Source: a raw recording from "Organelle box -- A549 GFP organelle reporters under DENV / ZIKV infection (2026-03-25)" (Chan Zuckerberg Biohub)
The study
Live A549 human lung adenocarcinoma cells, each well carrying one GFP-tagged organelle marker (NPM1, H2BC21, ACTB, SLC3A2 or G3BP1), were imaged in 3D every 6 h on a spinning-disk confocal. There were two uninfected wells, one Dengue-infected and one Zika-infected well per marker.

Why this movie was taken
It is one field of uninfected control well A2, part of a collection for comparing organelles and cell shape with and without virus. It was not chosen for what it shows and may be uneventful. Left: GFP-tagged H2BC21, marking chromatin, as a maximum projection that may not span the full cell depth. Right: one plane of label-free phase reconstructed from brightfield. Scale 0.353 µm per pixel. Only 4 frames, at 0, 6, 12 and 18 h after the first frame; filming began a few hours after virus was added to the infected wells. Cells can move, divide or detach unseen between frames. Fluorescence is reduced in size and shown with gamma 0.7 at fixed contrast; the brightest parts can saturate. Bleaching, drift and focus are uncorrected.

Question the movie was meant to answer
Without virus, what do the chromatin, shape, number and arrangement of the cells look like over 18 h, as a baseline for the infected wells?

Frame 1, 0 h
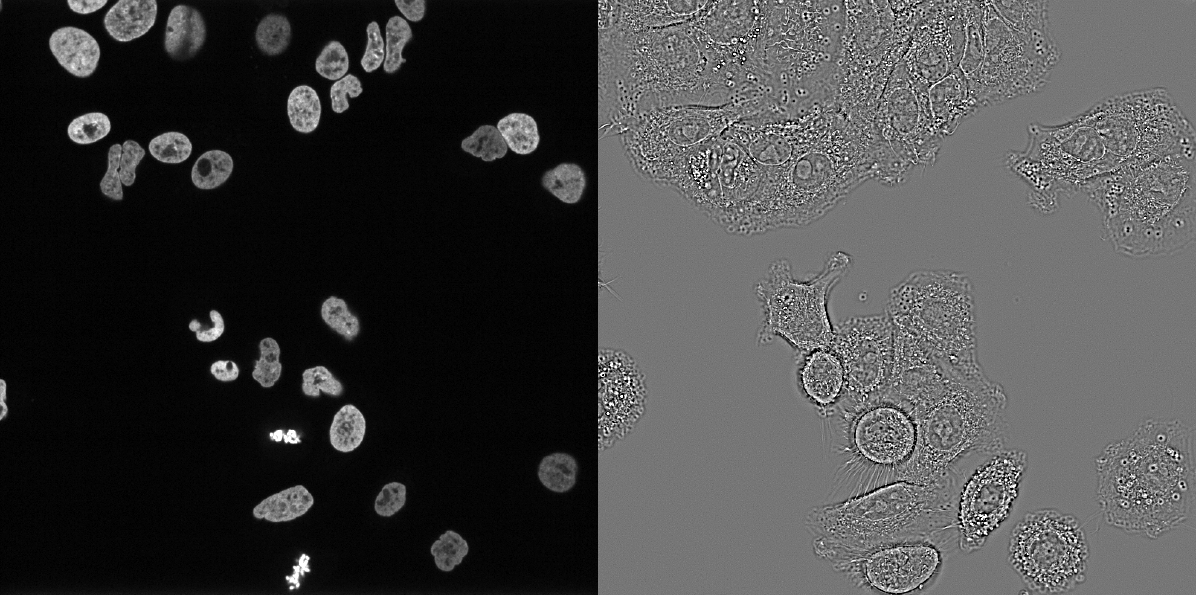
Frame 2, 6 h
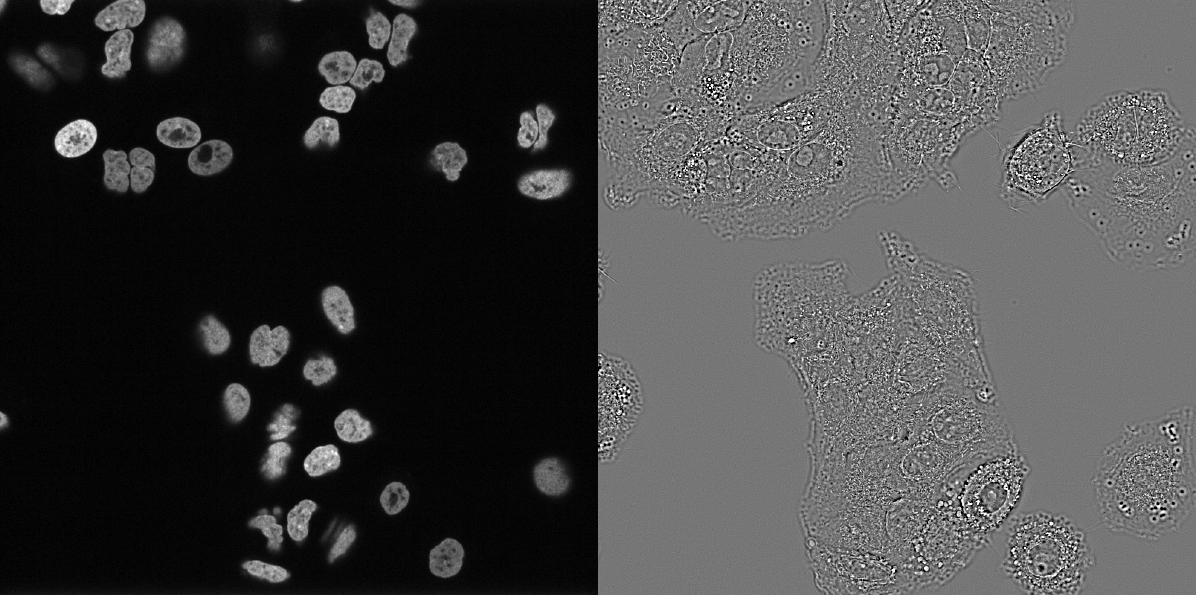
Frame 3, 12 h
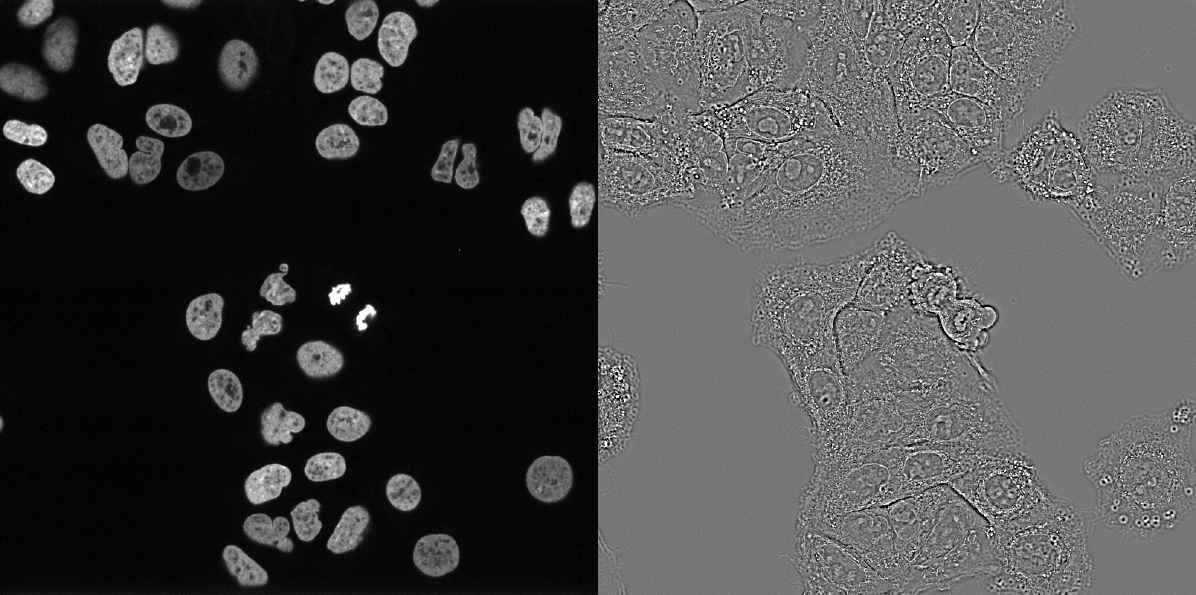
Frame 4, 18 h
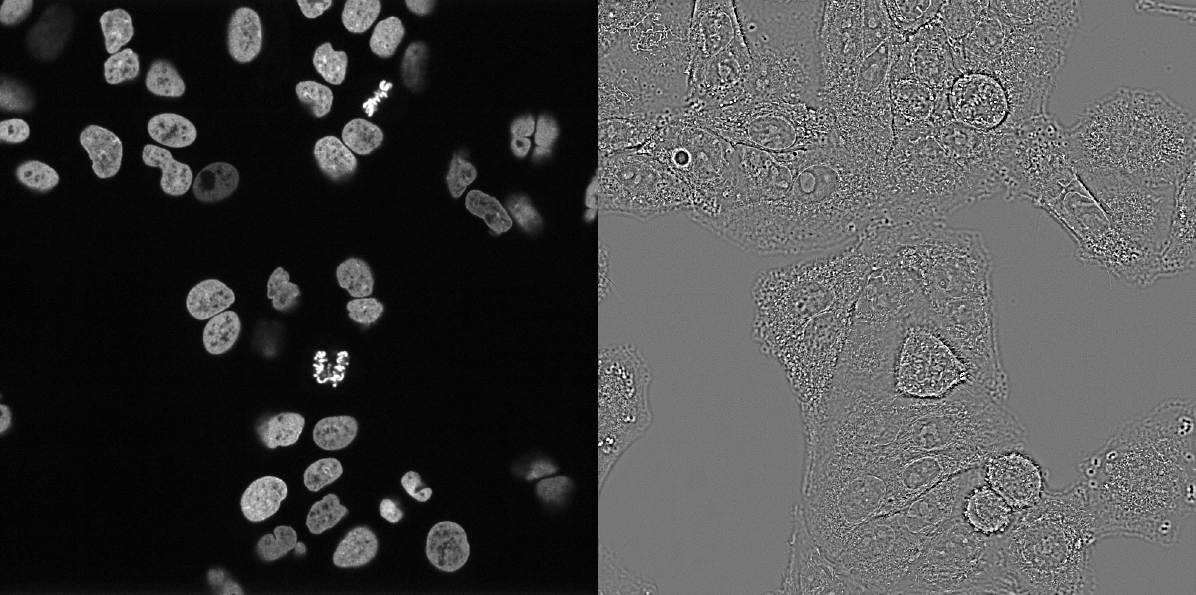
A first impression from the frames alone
A nucleus irregular from the start yields two misshapen nuclei, and one of them nearly vanishes in place. By position, one line of nuclei can be followed: snowman-shaped and dim at 0 h, deeply cleft at 6 h, then two misshapen nuclei at 12 h, one with a stalked chromatin body and the other with lobes at its edge. At 18 h the upper one is still sharp and irregular. Where the lower one lay there is only a faint, large blur, although nearby nuclei are in focus, so a field-wide focus change cannot explain it. Two readings are open. A defective mitosis of an already abnormal cell may have passed on the nuclear damage, with one product then leaving the sheet plane, swelling or breaking down. Or the lobed nucleus may have split without a normal mitosis, since no compacted chromosomes were seen. Micronuclei and nuclear buds are known in cancer lines; the selective loss of one of two damaged products from the focused layer is the part worth checking. No rounded or fragmenting cell is evident there in phase, so death is not shown.

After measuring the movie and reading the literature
Misshapen nucleus that 'vanished' probably left the imaged depth
In uninfected lung cancer cells one irregular nucleus was probably followed by two irregular ones, and one of these later showed only as a faint blur, most likely because it moved out of the imaged depth, since similar blurs in these movies are followed by full nuclei nearby.

Three tests that the explanation needs could not be run: a z-stack at 18 h, dense frames between 6 and 12 h, and later frames. Division, depth and survival are inferred for this single lineage.

What is seen. In the upper middle of the lower sheet there is a dim two-lobed nucleus at 0 h, a cleft one at 6 h, two irregular nuclei at 12 h, and at 18 h one sharp irregular nucleus with a blur below it. The blur is real: box sum 46 against about -4 in empty boxes, and 384 for the lower nucleus earlier. Links are positional.

The split. The products have similar projected signal (321, 384), whose sum is near that of the cleft nucleus after allowing for the dimmer 6 h frame. Phase shows a boundary between them. An ordinary mitosis would usually be missed at 6 h spacing, so the absence of a mitotic figure says little. Division without mitosis was reported in A549 under cisplatin (PMC10858565); nothing here requires it.

The shape. A metaphase plate at 0 h is followed by irregular nuclei and later a lobed one at that place. But daughters of the mitosis seen at 12 h look fairly smooth at 18 h, and the pair in question are the two least regular of 17 objects in the lower sheet. So they are unusual in degree. Inheritance of damage is untested with one lineage. Protrusions arising within 12 h of mitosis are known in mouse fibroblasts (PMC13761373).

The vanishing. I looked for the same fading elsewhere. All 6 of 6 fade sites at 6 h, in three of five movies, have a full nucleus nearby at 12 h. One in this movie was almost as faint (0.040 against 0.035). At 18 h other nuclei of this field also faded, at upper left and right. The projection may not span the cells' depth, so it can by itself produce a local blur. Against this, the returns all follow the 6 h frame, the softest in 4 of 5 movies; no 18 h fade can be followed; and phase texture at the blur is below that of all 38 in-focus objects in the frame. That last result fits either a nucleus out of plane or one that has gone. No rounding or fragments are visible.

No paper reports this field. The observation is confirmed; the disappearance is probably an effect of imaging depth. Low interest; the original 18 h z-stack would decide.

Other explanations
1. Breakdown or loss of the lower daughter (about 10%). For: 88% of projected signal lost; flattest phase texture. Against: no rounding, fragments or condensed chromatin seen; 6 of 6 comparable fades have a nucleus nearby afterwards.
2. Division without mitosis (about 5%). For: lobed and cleft interphase nucleus, no mitotic figure. Against: a mitosis of about an hour is usually missed at 6 h spacing (established knowledge); a cell boundary appears between the products.
3. Wrong links (about 15%, overlapping the others). For: 6 h gaps. Against: the large upper-left pair at 18 h (joint 1013) fits the two left-hand nuclei of 12 h (496 and 340) better than two daughters of one, leaving the blur as the lower product (inference).
4. Inherited nuclear damage: untested, n=1. For: the pair are the least regular of 17 objects at 12 h. Against: other nuclei here are lobed without a traced abnormal mother.
5. Bleaching, or field-wide focus alone: rejected as sole cause because adjacent nuclei stay bright; a modest focus change at 18 h may contribute.

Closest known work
Nearest opened: PMC13761373 (passages). Same: nuclear protrusions typically appear within 12 h after mitosis. Differs: mouse fibroblasts, NLS-GFP, no fading daughter.
PMC10308086 (opened, passages): nuclear shape changes after mitosis with cell spreading and excess lamina area; a model, no lineage.
PMC10858565 (opened, passages): amitotic division of A549 reported at 12 µM cisplatin; cells here were given no such drug in the record.
PMC7502055, PMC6505630 (not opened, search abstracts only): fate of micronuclei, and missegregation of their chromosomes at the next division.
Left as new: nothing established; only one positional lineage.

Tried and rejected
Phase-panel registration gave inconsistent shifts and was not used. Projected signal as DNA content: rough check only. Whole-movie solidity counts mix touching with lobed nuclei, so no rate is given. My earlier argument that lobed daughters are simply ordinary was narrowed: by position, daughters of the mitosis seen at 12 h look fairly smooth at 18 h, and this pair are the two least regular of 17 objects.

